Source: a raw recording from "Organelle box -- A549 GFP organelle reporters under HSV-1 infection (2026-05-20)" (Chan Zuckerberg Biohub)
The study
Live A549 human lung adenocarcinoma cells, each well carrying one GFP-tagged organelle marker, were left uninfected or infected with mCherry-tagged herpes simplex virus 1 at MOI 3 and imaged by spinning-disk confocal. With this marker, 9 uninfected fields (well A4) and 16 infected fields (well B4) were filmed.

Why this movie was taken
It is one uninfected control field from well A4, for comparison with the infected well. Four panels show the same field. Top left: GFP-tagged VPS35, a marker for retromer / endosomes, as a maximum projection that may not span the cells' whole depth. Top right: label-free phase, one plane. Bottom left: the virus's mCherry channel, one plane; no virus was added here. Bottom right: Hoechst (DNA), one plane. Scale 0.349 µm per pixel. There are 8 frames, at 0, 3, 6, 9, 12, 15, 18 and 21 h after virus was added to the infected wells, so cells can move, divide or detach unseen between frames. Fluorescence is shown with gamma 0.7 and fixed contrast; the brightest parts can saturate. Bleaching, drift and focus are uncorrected. Fields of one well may overlap and are not independent replicates. The recording was not chosen for what it shows and may be uneventful.

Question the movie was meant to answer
Without infection, do the VPS35 signal, the cells and their nuclei change over 21 h, and if so how?

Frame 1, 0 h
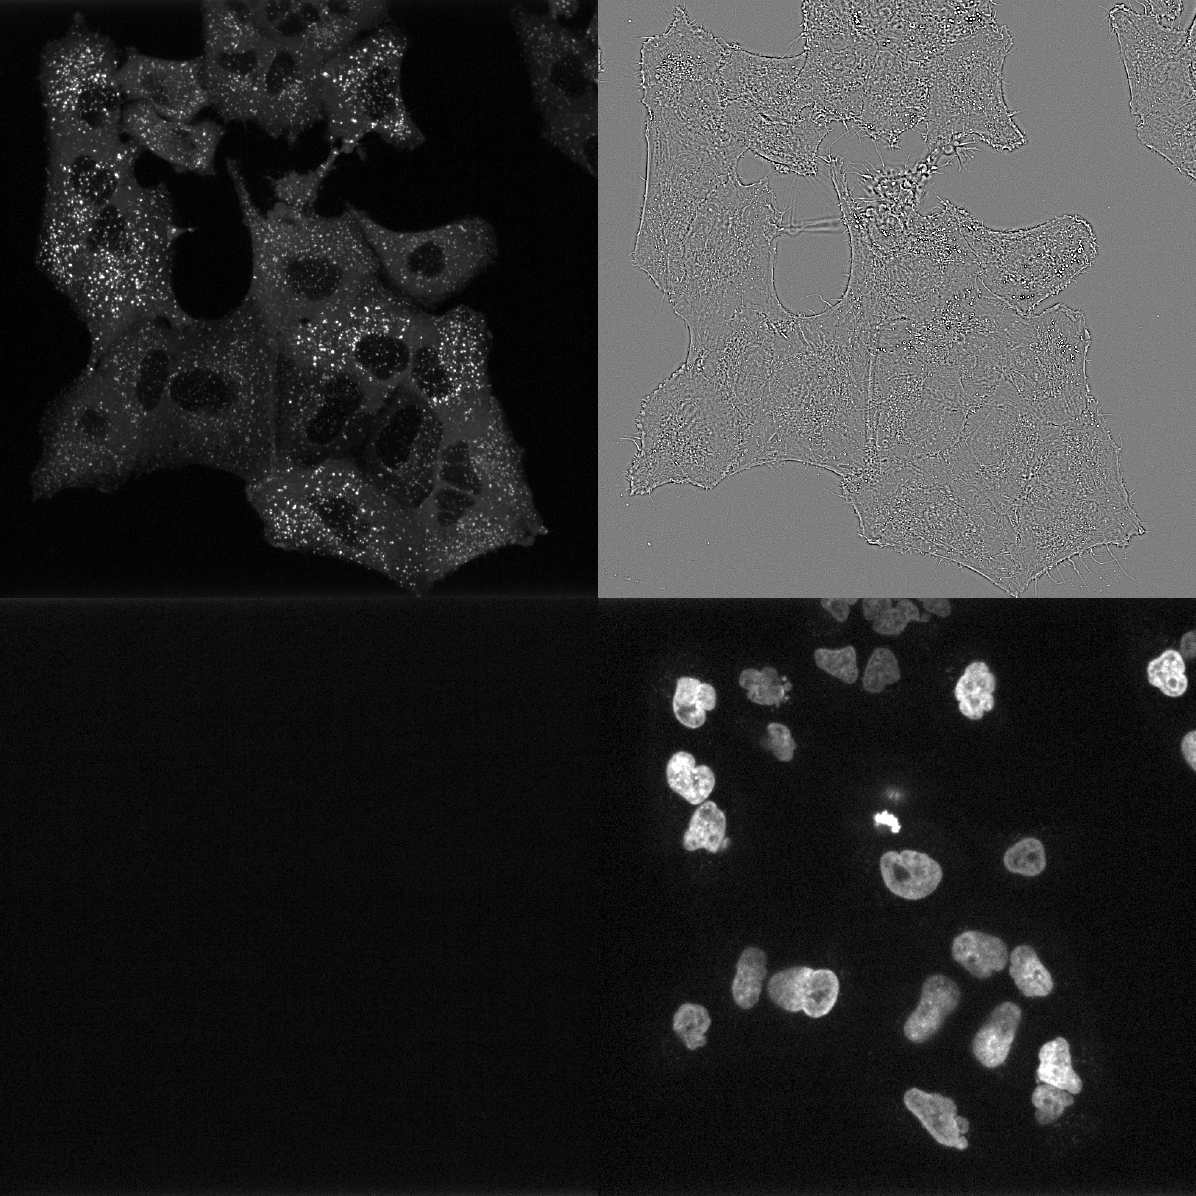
These A549 lung carcinoma cells grow as a flat, cohesive island, and GFP-VPS35 reports where they assemble retromer. VPS35 is the scaffold of that complex: in other work, it is recruited from the cytosol to endosomes by Rab7 and SNX3, where it sorts receptors back to the Golgi or plasma membrane and away from lysosomes. Each cell should therefore show a membrane-bound pool over a soluble one, and it does, as puncta scattered through a diffuse cytoplasmic haze that is largely excluded from nuclei. Cells differ strongly, some packed with bright puncta and neighbours mostly hazy with fine dots, probably reflecting uneven expression or endosome load.

The experiment asks how far this pattern drifts without virus; the mCherry channel is empty, as expected. Most cells are spread and joined, with thin protrusions at free edges. Their interphase nuclei are often lobed, some with small DNA bodies alongside that resemble micronuclei or blebs, so irregular nuclei here cannot be blamed on infection. One contracted, bubbly cell near the gap in the island holds very compact, intensely Hoechst-stained DNA with a fainter, out-of-focus mass beside it. It could be dying, with pyknotic chromatin, or finishing mitosis with one chromosome set out of plane; later frames may decide.

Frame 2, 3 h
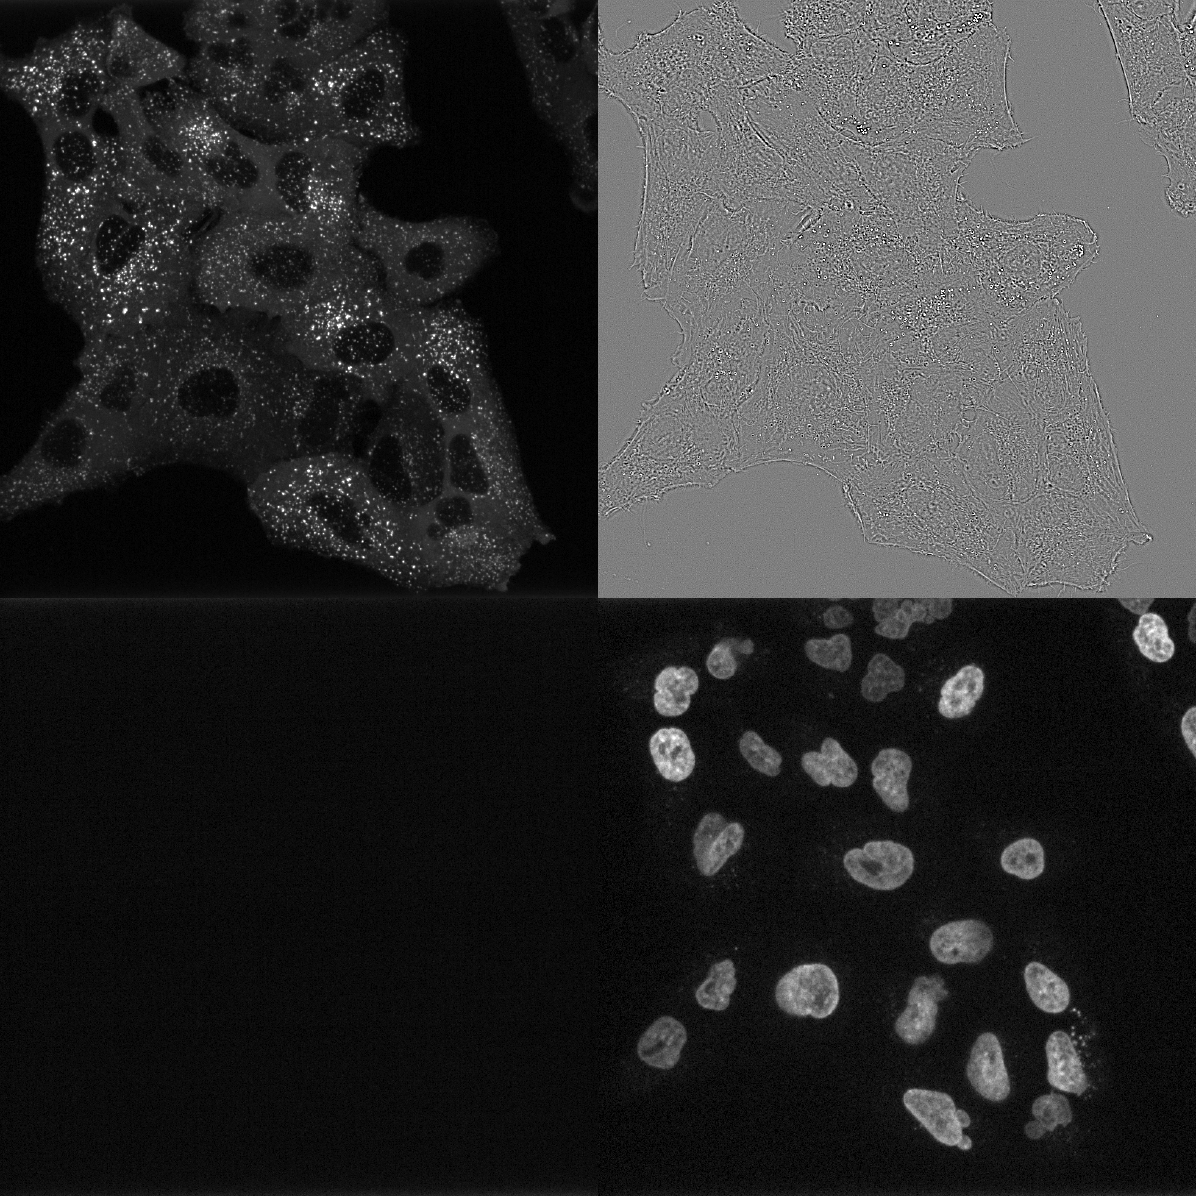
The contracted cell most likely finished dividing, which favours the mitosis reading over death. Its compact DNA and the faint mass beside it are gone, and two decondensed nuclei of similar size and brightness now lie in its area, while the surrounding nuclei can still be matched to their earlier positions. The bright and faint masses were therefore probably sister chromosome sets at different depths, with the final separation falling between frames.

The presumed daughters have flattened and, with their neighbours, closed most of the gap. Each carries a dense patch of VPS35 puncta on the side of its nucleus facing away from its sister. Dynein may be holding endosomes near each centrosome; in other work, RAB5 endosomes gather at spindle poles in mitosis (PMC6163544). The patches need not come from division, though, because an undivided cell nearby carries one at least as dense beside its nucleus, and no marker here shows centrosomes.

Elsewhere, VPS35 keeps its puncta-over-haze pattern and its cell-to-cell differences. Small Hoechst-positive dots, faint at 0 h, are now brighter beside one right-edge nucleus; they could be DNA fragments or dye in lysosomes. The mCherry channel remains empty.

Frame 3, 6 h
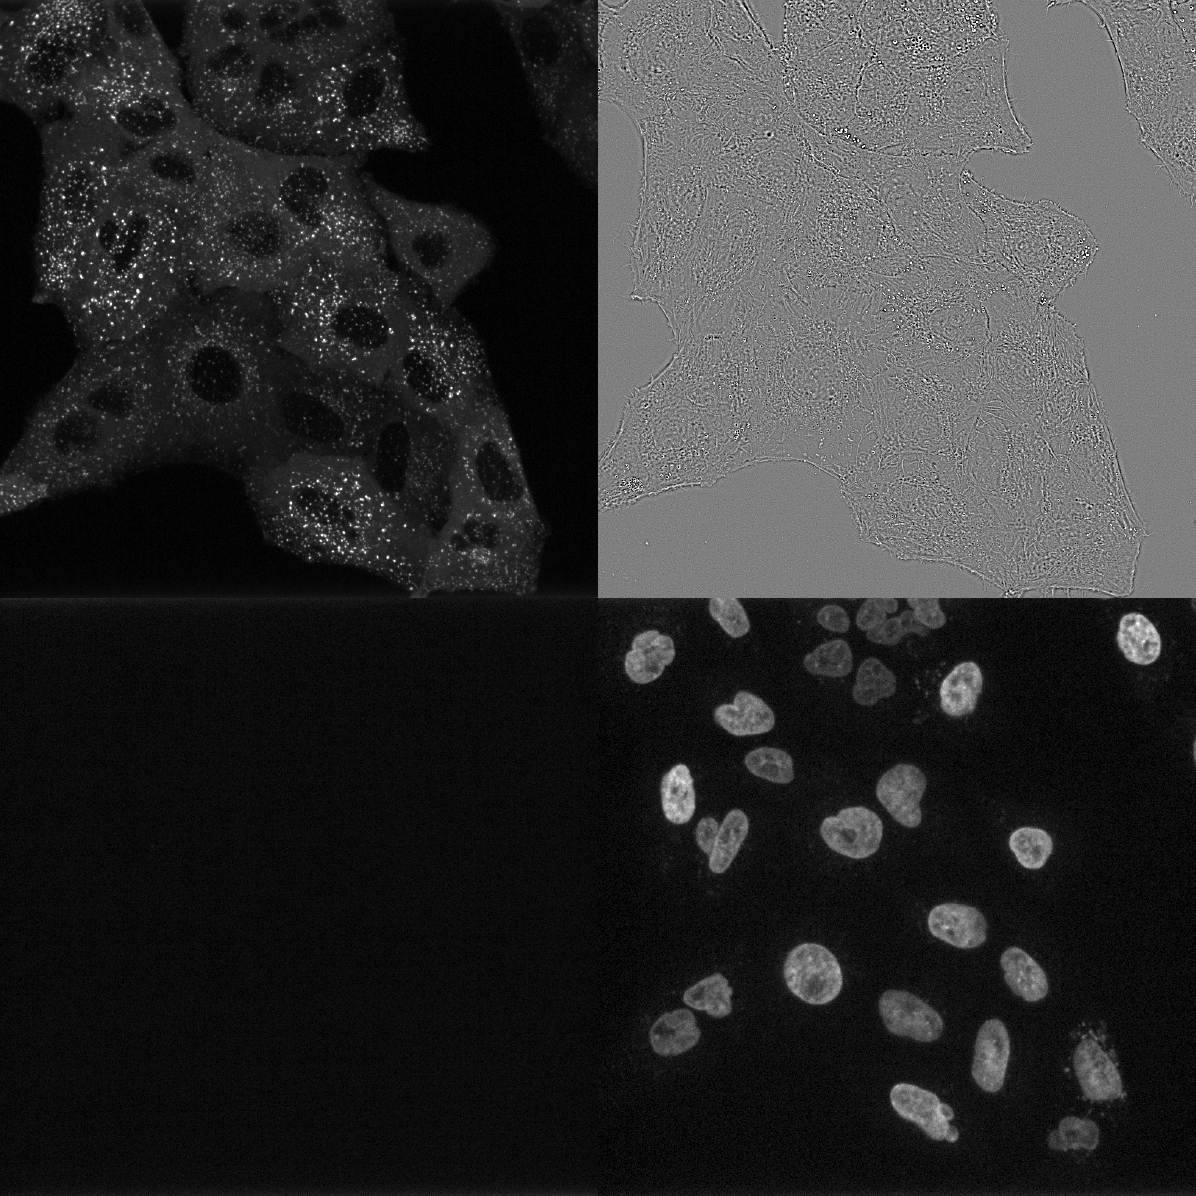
The island stays cohesive while its cells crawl past one another, and the presumed sisters separate. The lobed daughter nucleus now best matches a notched one of the same area and brightness about 34 µm farther toward the upper-left edge, while its sister has moved only about 6 µm. It shifted toward the side where its VPS35 patch had lain, and a patch still lies on that side, as expected if endosomes and centrosome face the leading side, though the match is tentative after a 3 h gap. Both patches have loosened somewhat into more scattered puncta. The dense patch in the undivided neighbour loosened too, so this loosening is not specific to daughters.

Nuclear shape is also labile: one ragged nucleus is now a smooth oval and a large irregular one nearly round, probably as cytoskeletal tension changes during spreading.

Hoechst dots now lie around more of the right-edge nucleus and have become clearer beside a second, upper one. Both nuclei remain intact, which favours dye in lysosomes over DNA fragments. VPS35 still varies between cells, and mCherry remains empty.

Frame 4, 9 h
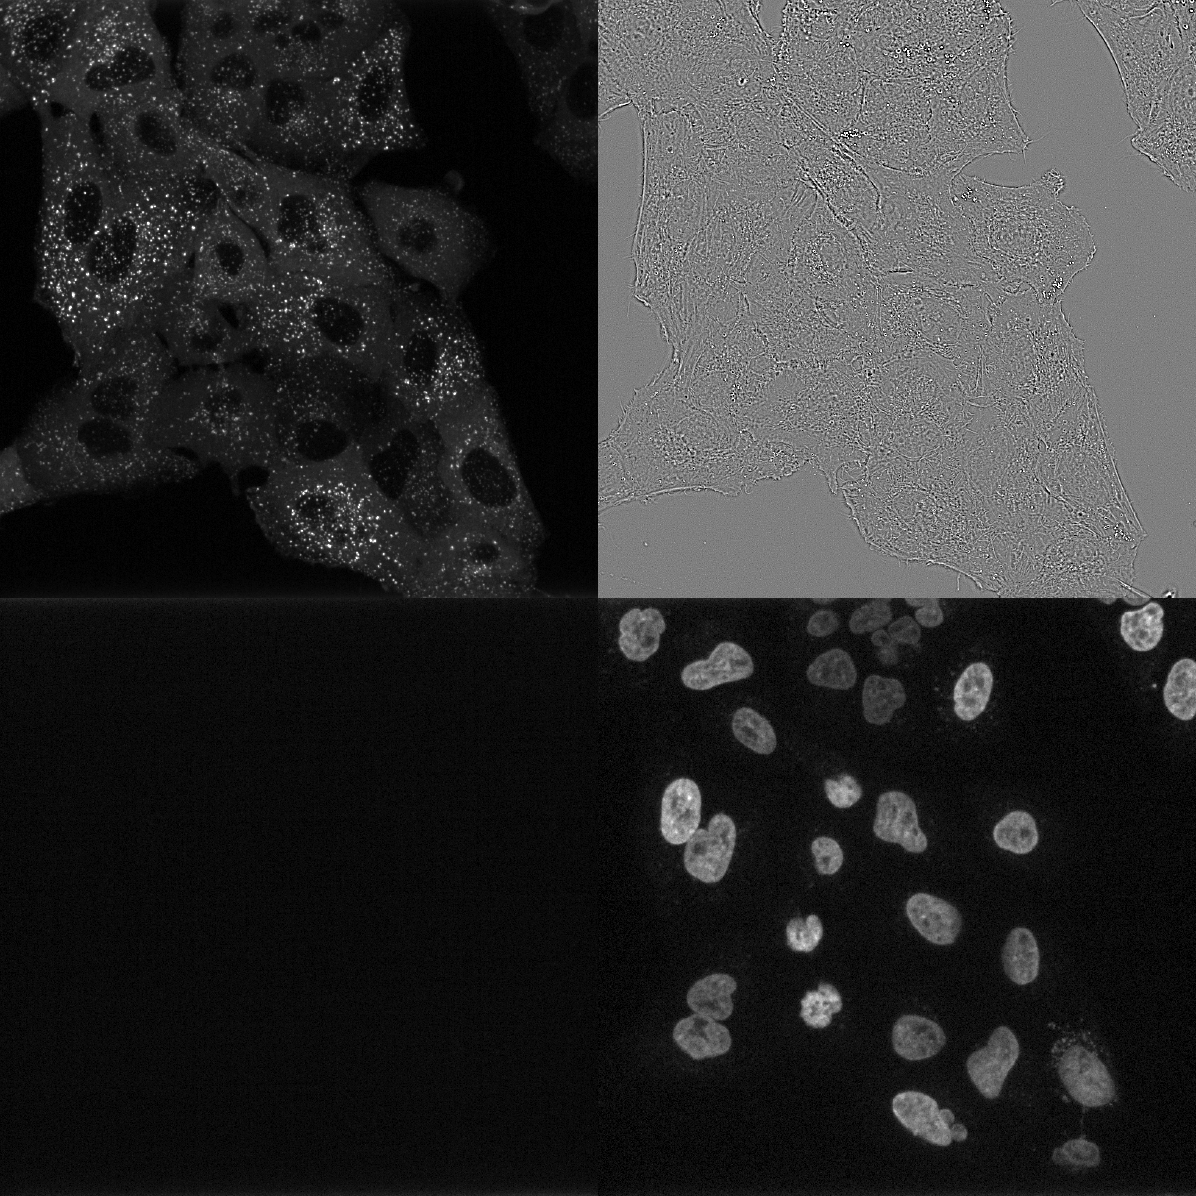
Two cells have divided, so the island is proliferating as well as rearranging. The two largest nuclei in its middle, one notched and one round, have been replaced by two pairs of much smaller nuclei, the lower pair and the upper member of the other bright and lumpy, as expected while chromatin decondenses in early G1. Mitosis fell between frames. The earlier rounding and large size of the round nucleus therefore probably reflected late-cycle growth more than spreading tension.

The daughters have flattened, with narrow clefts beside them where contacts have probably not fully resealed. VPS35 puncta lie around the daughter nuclei, without patches as dense as those at 3 h, so strong clustering does not follow every division. The daughter that crawled away after the first division still has a dense patch beside its notched nucleus, so a patch can also outlast division by hours.

A thin Hoechst-positive strand now spans the nucleus with surrounding dots and the smaller one below it. This could be a chromatin bridge drawn out as they separate, which keeps DNA fragments possible for the dots. VPS35 remains punctate and variable between cells; mCherry remains empty.

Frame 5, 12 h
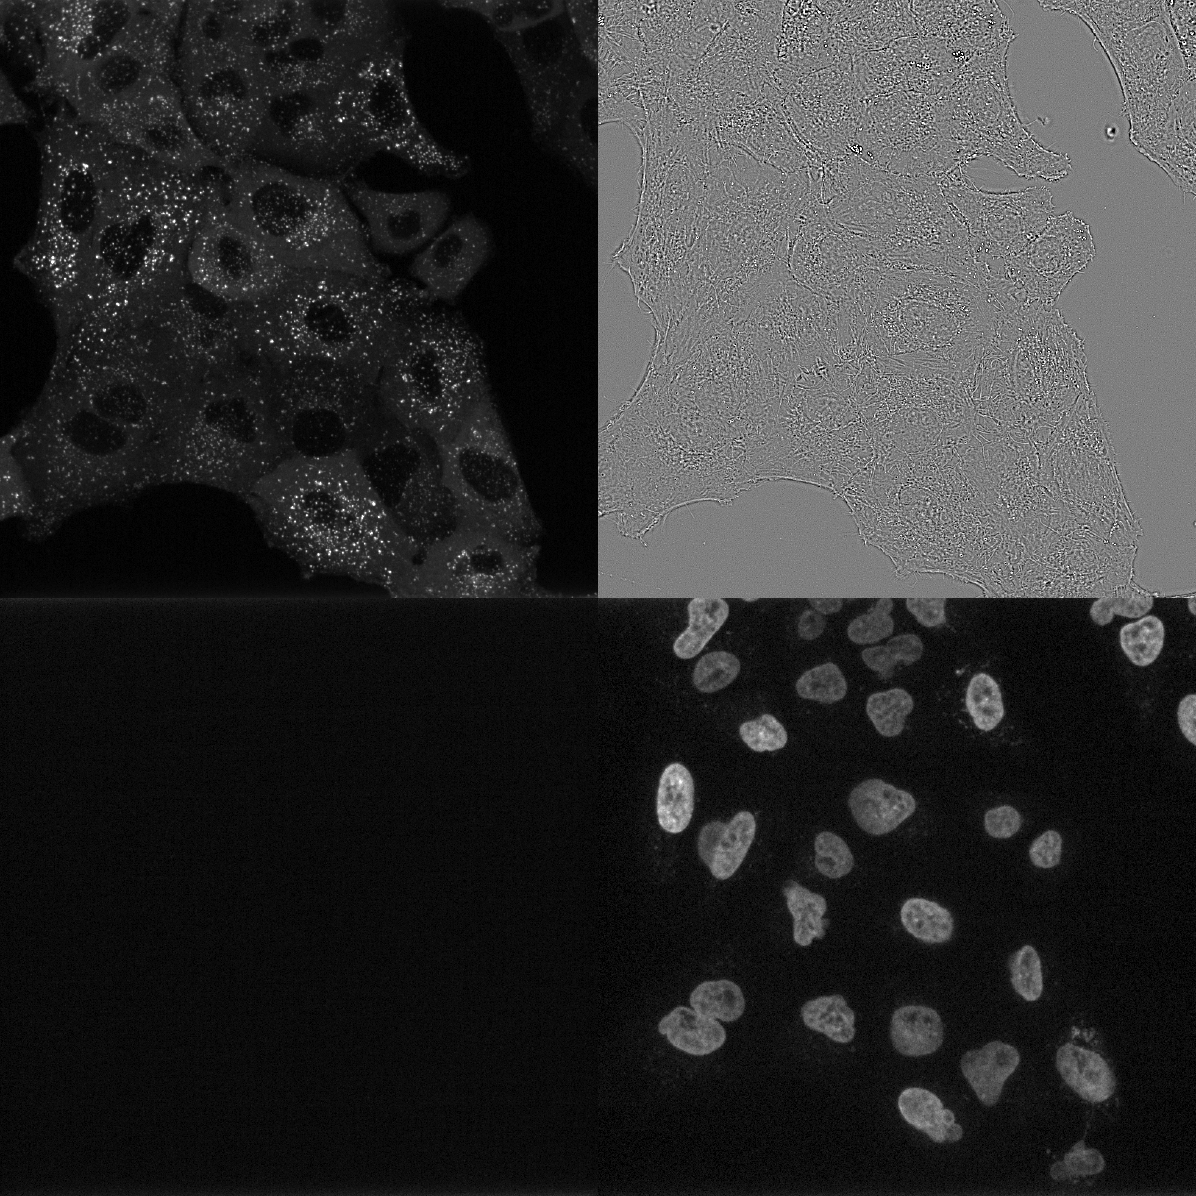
Proliferation continues at the island's edge: the hazy cell bordering the gap has divided, leaving two smaller nuclei in two small, adjoining cells. Both daughters keep their mother's dim haze and sparse VPS35 puncta, as expected if cytoplasm and endosomes are shared out at division, so differences between cells can pass through mitosis.

The daughters seen at 9 h are progressing through early interphase. The lower pair's nuclei have enlarged and dimmed as chromatin spreads through a growing volume, though both remain irregular. The upper pair's lower nucleus has also grown; its sister may be the bright, lumpy nucleus now about 34 µm toward the upper left, where neighbours shifted too. Clefts beside these cells have largely closed, probably as junctions re-formed.

The Hoechst dots near the right edge have gathered into a cap beside their intact nucleus, favouring perinuclear lysosomes. The faint strand persists and the smaller nucleus now tapers into it, as a chromatin bridge under tension would make it do. VPS35 stays punctate; mCherry stays empty.

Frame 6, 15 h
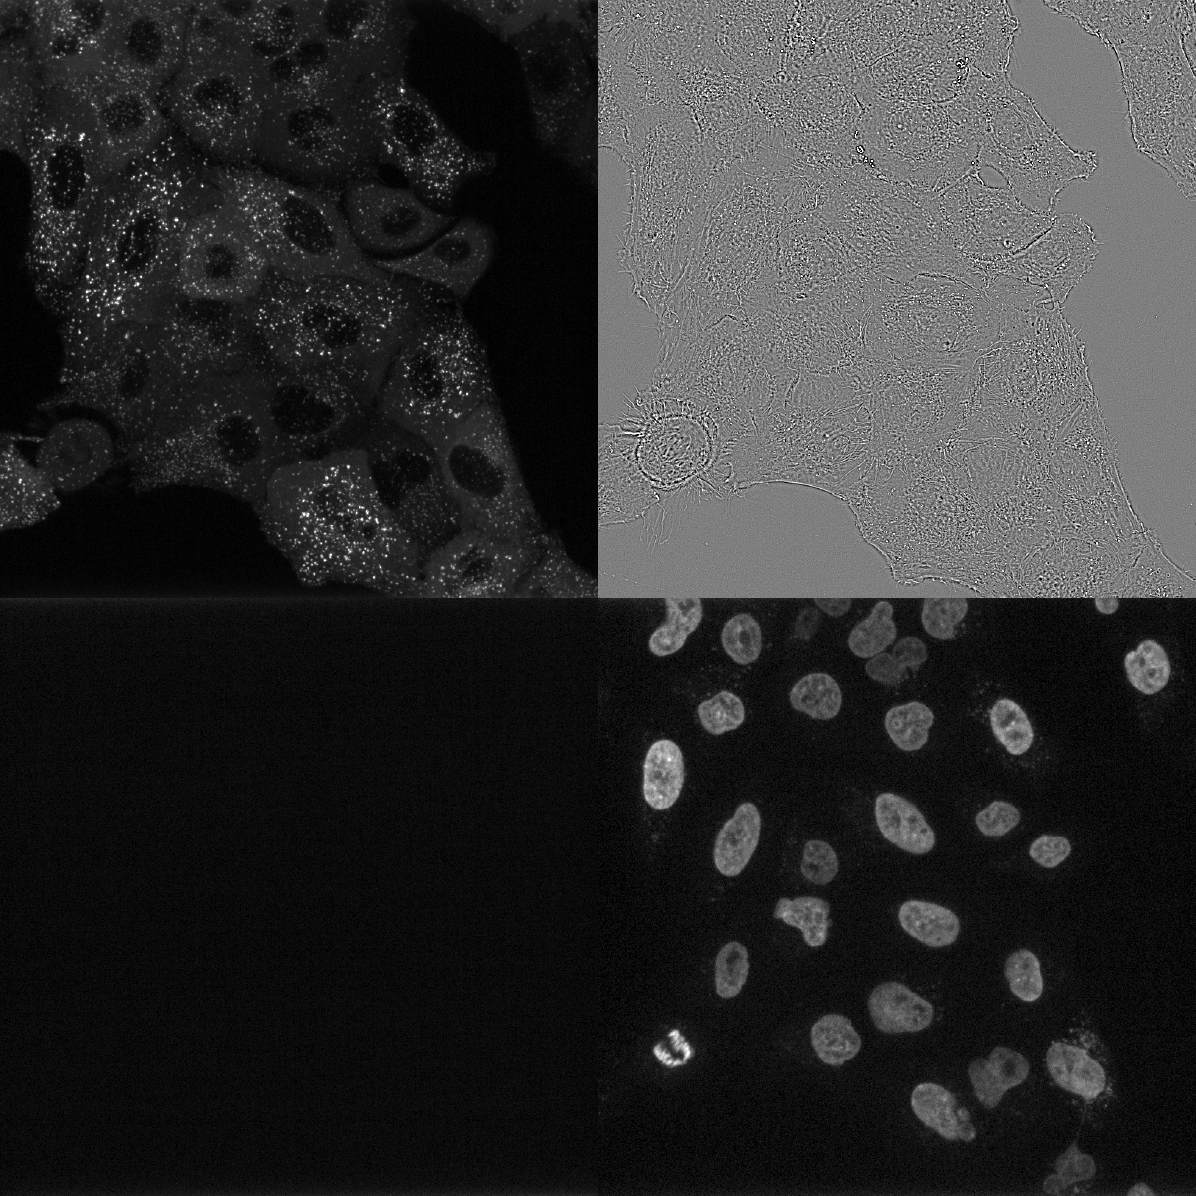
A cell at the island's lower-left edge is caught in mitosis, the second division this movie shows in progress after the contracted cell at 0 h. One of the two touching nuclei there at 12 h, probably the lower, has become an open ring of very bright, condensed chromosomes. This fits prometaphase or metaphase viewed nearly along the spindle axis, though early anaphase is possible. The cell has rounded up, leaving fine retraction fibres on the substrate, as expected when adhesions shrink and cortical tension rises. Its VPS35 haze no longer spares a nuclear area, dipping only slightly at the chromosomes, consistent with nuclear-envelope breakdown mixing the soluble pool. Its few puncta may reflect a dim mother or membranes outside the projection, so they do not show retromer loss.

The gap-edge daughters stay dim. The lower-right nucleus still tapers toward its persistent Hoechst strand, in keeping with a chromatin bridge under tension, and the rounded outline of its cell, visible in the VPS35 haze, suggests that the strand runs between two cells. Elsewhere VPS35 remains punctate and variable; mCherry stays empty.

